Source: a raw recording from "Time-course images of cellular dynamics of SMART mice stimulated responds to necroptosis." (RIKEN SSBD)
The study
The authors image primary peritoneal macrophages and embryonic fibroblasts from transgenic mice expressing SMART, an ECFP/Ypet FRET sensor built on an MLKL fragment that reports RIPK3-MLKL activation. Cells are untreated or given cell-death stimuli, some with the RIPK3 inhibitor GSK'872 or on Ripk3 or Mlkl knockout backgrounds.

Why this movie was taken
It is one recording of a set comparing stimuli, inhibitor and genotypes. It shows wild-type macrophages given 1 µM BV6 (IAP inhibitor) and 20 µM zVAD (caspase inhibitor); when these were added relative to the clip is unknown. Left, grey: summed CFP + FRET fluorescence. Right: the same cells, hue showing FRET/CFP ratio relative to the first two frames (blue 0.8 or less, cyan 0.95, green 1.1, yellow 1.25, red 1.4 or more); the ratio rises with RIPK3-MLKL activation. Pixels too dim for a ratio are grey; hue is unreliable in dim areas and at moving edges, and bleaching is not corrected. Widefield, 60x oil, 37 °C, small crop, 0.107 µm/pixel. 20 frames at a listed 5 min interval (0 to 95 min, no timestamps), excerpted from an 80-frame recording; start unknown.

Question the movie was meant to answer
Do the FRET/CFP ratio, brightness and shape of wild-type macrophages change under BV6 + zVAD and, if so, when and in which cells?

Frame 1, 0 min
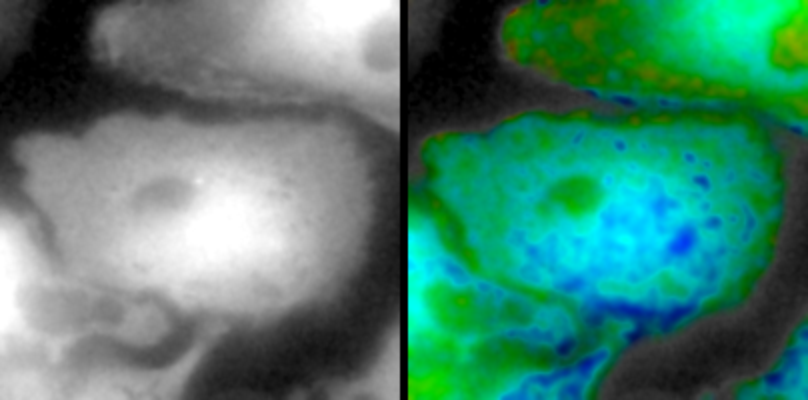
These are living peritoneal macrophages carrying SMART, a sensor whose FRET rises when the RIPK3-MLKL necroptosis pathway is engaged. From other work, cIAPs normally ubiquitinate RIPK1 and hold it in survival signalling, while caspase-8 restrains any RIPK1-RIPK3 complex that begins to assemble. It can cleave both kinases, but in mouse cells RIPK3 cleavage proved dispensable for that brake, whereas uncleavable RIPK1 makes cells sensitive to TNF alone [PMC11094093]. BV6 depletes the cIAPs and zVAD blocks the caspases, so both brakes are off. RIPK1 can then recruit RIPK3, probably helped by TNF the macrophages make themselves, and RIPK3 phosphorylates MLKL, which oligomerises and permeabilises the plasma membrane. The movie asks whether and when each cell crosses that threshold.

At this point the central macrophage looks intact and not yet committed. It is broadly spread with a ruffled margin, and it retains bright sensor throughout its cytoplasm, so its membrane has not leaked. The cytoplasm is brightest where the cell is probably thickest; a dimmer oval beside it is probably the nucleus, which holds less sensor. Its FRET/CFP ratio is near baseline, partly by construction, since this frame helps define the reference. The neighbour above reads somewhat higher along its thin, dim edge, where the ratio is unreliable, so I would not call that activation. Below, neighbouring cells overlap in folded processes.

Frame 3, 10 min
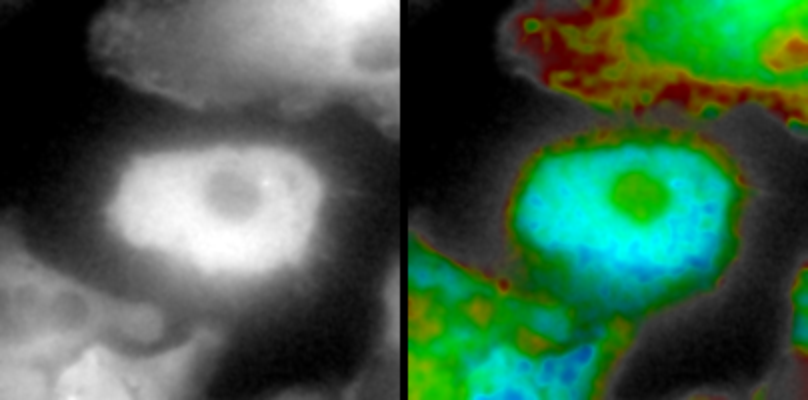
The central macrophage is pulling in its spread margin and rounding up. Its footprint shrinks to roughly half within 10 min: the lower and side margins withdraw by 5 min, and the upper and left margins follow. The cytoplasm outside the already bright centre brightens as it compacts, so sensor from the thin lamella has probably gathered into a taller body, with no sign of a leak. Actomyosin contraction with loosening adhesions would act this fast; a faint thread at one side may be a retraction fibre. Ordinary macrophage movement could look the same.

The cell body's FRET/CFP ratio stays near baseline, so this contraction precedes any clear RIPK3-MLKL signal. The dim oval becomes rounder and reads somewhat higher, but it holds little sensor, and nuclei read high in untreated macrophages too.

The upper neighbour's ratio rises strongly across its thin lamella and modestly in its brighter body, but this is probably not activation. The rise comes in one step by 5 min, when the central and lower-left cells step up as well, and the bodies then hold level. A change in background or focus would do this to all cells and most to thin regions. The neighbour keeps its sensor.

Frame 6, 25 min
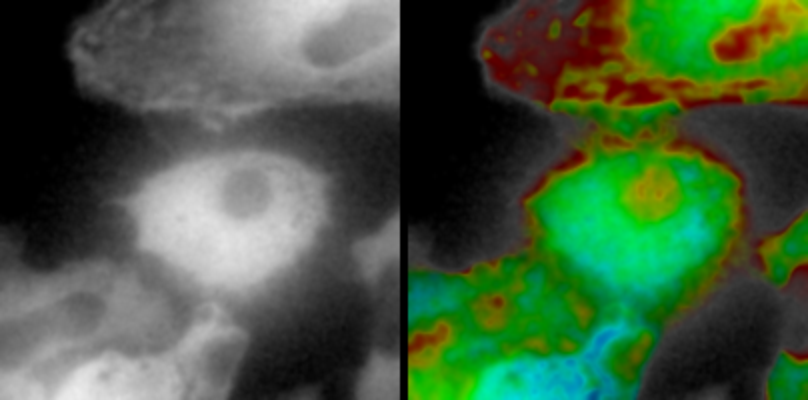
The central macrophage's FRET/CFP ratio now climbs, the first sign that it may be engaging RIPK3-MLKL. The ratio stays near baseline at 15 min, starts up by 20 min and is modestly raised across most of the cell body by 25 min. The rise follows the contraction, as expected if RIPK3 activity is building up. Still, the cytoplasm dims over the same interval, and dim regions tend to read high here, so part of the rise may be artefact. The bright neighbour below stays low, which argues against a field-wide drift.

The dimming could mean early sensor loss, but the cell keeps a defined margin, a distinct dim oval (probably its nucleus) and no balloon. It widens slightly after 15 min, so some thinning, bleaching or focus change is as likely.

The upper neighbour is still active: its lamella advances and ruffles, and a faint veil reaches toward the central cell by 25 min. That motility makes its high lamellar ratio weak evidence for necroptosis.

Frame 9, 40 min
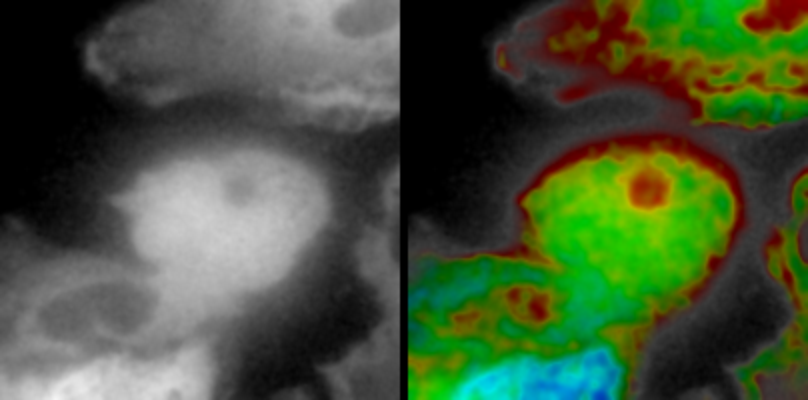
The central macrophage's ratio rise now looks like real RIPK3-MLKL engagement. Its cytoplasm climbs to nearly a fifth above its earlier level, with most of the gain by 30 min, a smaller step by 35 min and little more by 40 min. Low signal does not explain this: the dimmer lower-left neighbour reads lower, and parts of the bright cell below that match the central cell in brightness stay low. Activation therefore seems cell by cell, as expected if each cell assembles its own RIPK1-RIPK3 complex.

The macrophage's outline becomes rounder and smoother and its free side widens, which fits mild swelling. It dims gradually but keeps most of its sensor, so gross membrane rupture has not followed. The round dim area shrinks, from nearly 6 µm across at 20 min to about 3.5 µm at 40 min. Nuclei are the usual sensor-poor ovals in these macrophages, so this is probably the nucleus shrinking or becoming masked by sensor above and around it; a vacuole is less likely.

The lower-left macrophage spreads up against the central cell by 30 min and stays there, its own nucleus clear. The upper neighbour withdraws its veil by 35 min but keeps ruffling. Its body ratio changes little, so it shows no comparable activation.

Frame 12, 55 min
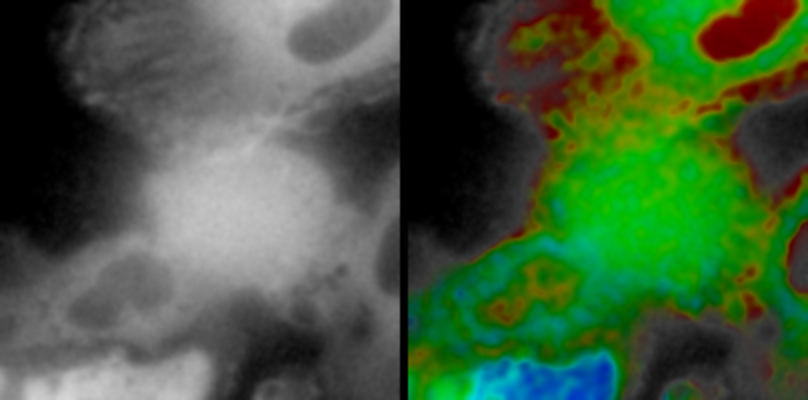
The central macrophage holds its raised FRET/CFP ratio through 50 min, slightly above the 40 min level at 45 min, then reads lower at 55 min. This plateau fits sustained RIPK3-MLKL engagement without lysis, since the cell stays compact and keeps most of its sensor. In other cells, ESCRT-III components can delay necroptotic death after MLKL activation [PMC6203740], but nothing here tests that.

The round dim area, probably the nucleus, fades by 50 min and can no longer be made out at 55 min, while the neighbours' nuclei stay distinct. The nuclear barrier may be failing and letting sensor in. In necroptotic L929 cells the nuclear protein HMGB1 spills into the cytoplasm before the plasma membrane ruptures [PMC6203740]. Cell rounding or overlap could also hide a nucleus, so this is a probable reading, not a proven one.

Its neighbours meanwhile close in. A process from the right-hand cell reaches it by 50 min, and by 55 min the upper macrophage has advanced its cell body and spread its lamella onto the upper margin. They may be probing a dying cell, or simply crawling; engulfment is not shown. Because widefield imaging sums overlapping cells, their sensor could lower the measured ratio, so the late drop need not mean MLKL switched off. The bright lower cell drifts lower still.

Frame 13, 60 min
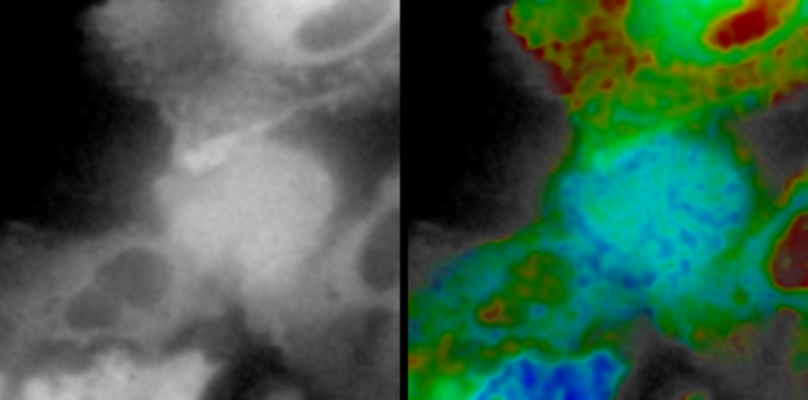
The central macrophage abruptly loses its raised FRET/CFP ratio, falling within 5 min to about or just below its starting level. It dims only slightly and stays compact, so this is not gross rupture. MLKL signalling might be shutting off, but such a fast drop to or below baseline could also reflect acidification or ionic change weakening Ypet, perhaps through early membrane permeabilisation. The nearby cells shift much less, so field-wide drift is not enough, although a focus change could contribute.

My earlier overlap explanation now looks weak, because the upper neighbour lying against this cell reads higher and would raise a mixed ratio.

That neighbour gathers a thick, bright ridge along the contact, where only a faint line lay at 55 min. The ridge reads higher than the central cell, so it is probably the neighbour's folded ruffle. It could be the lip of a phagocytic cup, but no enclosure is visible.

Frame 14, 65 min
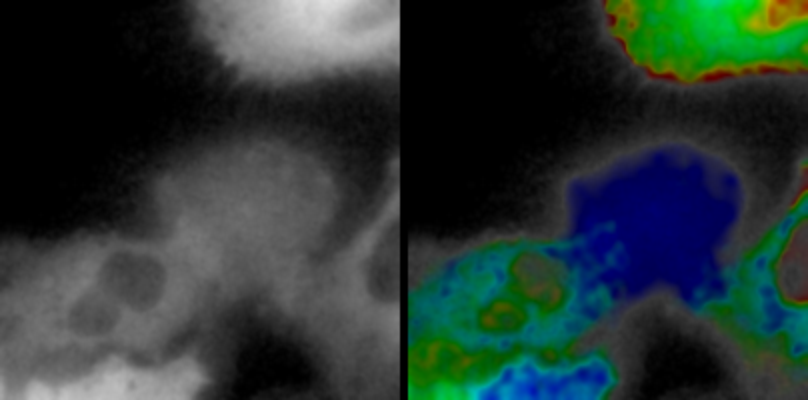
The central macrophage has probably now lysed. Within 5 min it loses roughly half its fluorescence or more, while keeping much of its compact footprint behind a blurred margin. That fits sensor escaping through a permeabilised membrane, about 40 min after the ratio began to rise. The lower-left neighbour stays about as bright, so bleaching or a field-wide focus change cannot explain the loss. No balloon is seen, though one could have come and gone between frames.

The cell's ratio also drops to the bottom of the scale, although dim regions here tend to read high. This strengthens the early-permeabilisation reading at 60 min. Ypet quenching, or autofluorescence dominating what remains, could lower it, so it need not mean that MLKL switched off.

The upper macrophage pulls its lamella off the dying cell and compacts into a brighter body with its ratio still modestly raised. The contact ridge vanishes with it, which fits a ruffle and argues against engulfment. The retraction resembles the central cell's early contraction, but may be ordinary motility.

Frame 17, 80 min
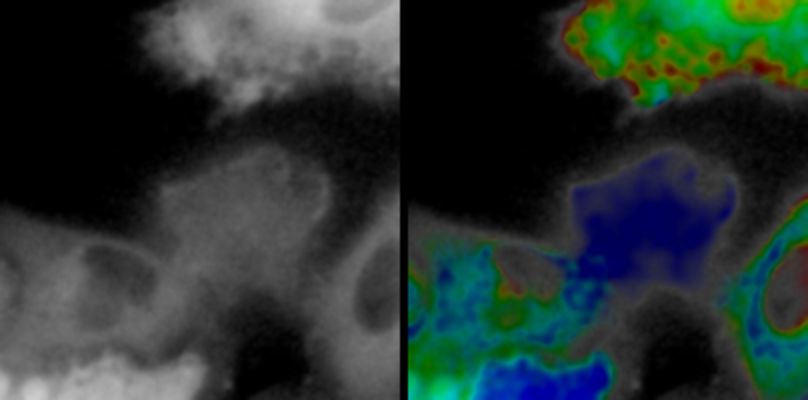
The central macrophage now behaves like a corpse. Its outline barely moves from 70 to 80 min, and it dims only slowly after the steep loss by 65 min. That fits rapid escape of soluble sensor through a ruptured membrane, leaving a ghost of trapped sensor plus autofluorescence. Its FRET/CFP ratio stays at the bottom of the scale, so whatever switched it did not reverse; with so little sensor left, it no longer reports MLKL activity.

A round, faintly rimmed dim area emerges near its upper margin by 70 min and persists. It could be a sensor-poor bleb, a vacuole or the nucleus.

The upper macrophage re-spreads a ruffled lamella by 75 min and thickens its edge by 80 min, so its earlier retraction was probably ordinary motility. The high ratio in its thin folds is still weak evidence of activation. The right-hand cell draws its lower process away from the corpse after 75 min. Neither neighbour engulfs it, and both keep their sensor.

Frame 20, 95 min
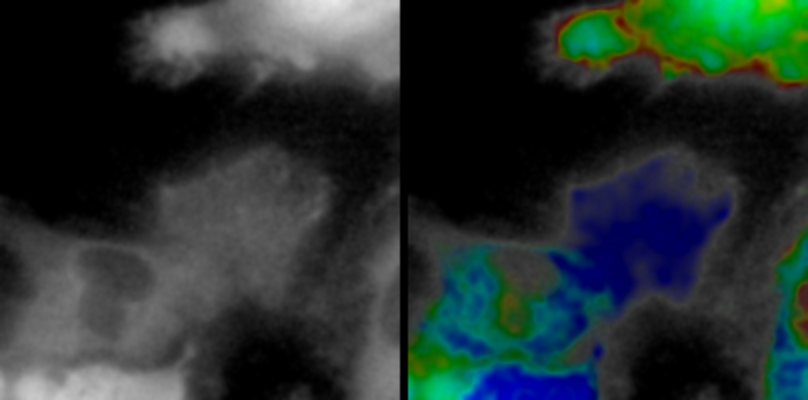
The central macrophage remains an inert corpse: its outline is fixed, it fades only slightly, and its FRET/CFP ratio stays at the bottom of the scale. The rounded dim area near its upper margin loses contrast without swelling, so it gives no sign of a growing bleb.

The neighbours are still alive and moving. The upper macrophage smooths its folded lamella and gathers into a brighter body, leaving a spiky lobe at its front. The highest ratios disappear from its interior with the folds and persist mainly along the thin edge, which supports an artefact there. Its bright body has held almost the same ratio since 5 min, with no climb and no sensor loss, so nothing suggests that it has engaged the pathway. The bright lower cell has drifted down throughout, in the direction expected of Ypet bleaching. The right-hand cell draws away, apart from a thin veil reaching toward the corpse at 90 min.

Only the central cell completes the sequence from contraction to ratio rise, abrupt fall and sensor loss. That fits asynchronous necroptosis, although this clip alone cannot establish RIPK3 dependence.

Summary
Macrophages normally restrain necroptosis through cIAPs, which limit RIPK1 death signalling, and caspase-8, which restrains the RIPK1-RIPK3 complex (cleavage of RIPK3 itself seems dispensable for this [PMC11094093]). BV6 and zVAD remove both brakes, so RIPK3 can phosphorylate MLKL, which permeabilises the plasma membrane. That mechanism is known from other work; SMART reports the RIPK3-MLKL step as a higher FRET/CFP ratio.

The central macrophage begins spread, with a near-baseline ratio. It contracts to roughly half its footprint by 10 min. Its ratio starts rising by 20 min, is clearly raised by 30 to 40 min and stays up through 50 min, about a fifth above its earlier level, while the compact cell widens slightly, dims gradually and keeps most of its sensor. Its sensor-poor oval, probably the nucleus, shrinks over this time and is lost from view by 55 min. The ratio then dips at 55 min, collapses at 60 min and reaches the bottom of the scale by 65 min, when about 60% of the remaining fluorescence is lost in 5 min. This is probably membrane rupture. An inert corpse remains to 95 min. The neighbours keep their sensor, and those whose margins are in view keep moving.

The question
Partly answered. In the central macrophage, shape changes first (0 to 10 min), the ratio rises next (20 to 50 min), and abrupt ratio loss (55 to 65 min) accompanies steep dimming (60 to 65 min). The 25, 55 and 65 min frames show the main stages. The rise is not a dimness artefact, because equally bright parts of the lower cell stay low. The upper macrophage's body steps up slightly by 5 min, together with other cells, and then stays level; the bright lower cell drifts down. Neither shows the full sequence. A macrophage in a second BV6 + zVAD clip repeats it, with a ratio rise followed by abrupt sensor loss about 25 to 30 min later. No cell followed the sequence in the two untreated and two GSK'872 clips examined. That agrees with RIPK3 dependence, but these are few cells with unknown drug timing and no membrane-integrity dye, so frequency and exact rupture time remain open. Counts across whole fields and the Ripk3 and Mlkl knockout recordings are needed.

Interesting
1. Two changes come before most sensor is lost: the nucleus fades from view by 55 min and the ratio falls sharply at 60 min. In the second dying macrophage the nucleus also fades in the last frame before loss, but the ratio dips only slightly. In L929 cells a nuclear protein escapes to the cytoplasm before plasma membrane rupture [PMC6203740], so nuclear barrier failure is plausible. Early permeabilisation may also let ions or pH change and weaken Ypet; MLKL dephosphorylation or autofluorescence is possible. I am confident of the order in this cell, but unsure of the causes. Faster imaging with a nuclear marker, a membrane-impermeant dye, a pH reporter and directly excited Ypet would separate these.

2. The macrophage contracts at least 10 min before its ratio clearly rises. The second dying macrophage also compacts before its rise and then widens, but an untreated one shrinks slowly without any rise. Death signalling may loosen adhesions before detectable MLKL engagement, or this may be ordinary motility. Confidence in a causal link is low. Comparing contraction frequency across untreated, GSK'872-treated and Ripk3- or Mlkl-knockout cells, then blocking ROCK, would test it.

3. Neighbours touch the dying macrophage before and around rupture; the upper one retreats by 65 min and the right-hand one after 75 min, and none visibly engulfs the corpse by 95 min. Clearance may be delayed or impaired, or contact may be incidental; confidence is low. Longer z-stack imaging with annexin V and a phagosome marker, compared with apoptotic corpses, would test this.

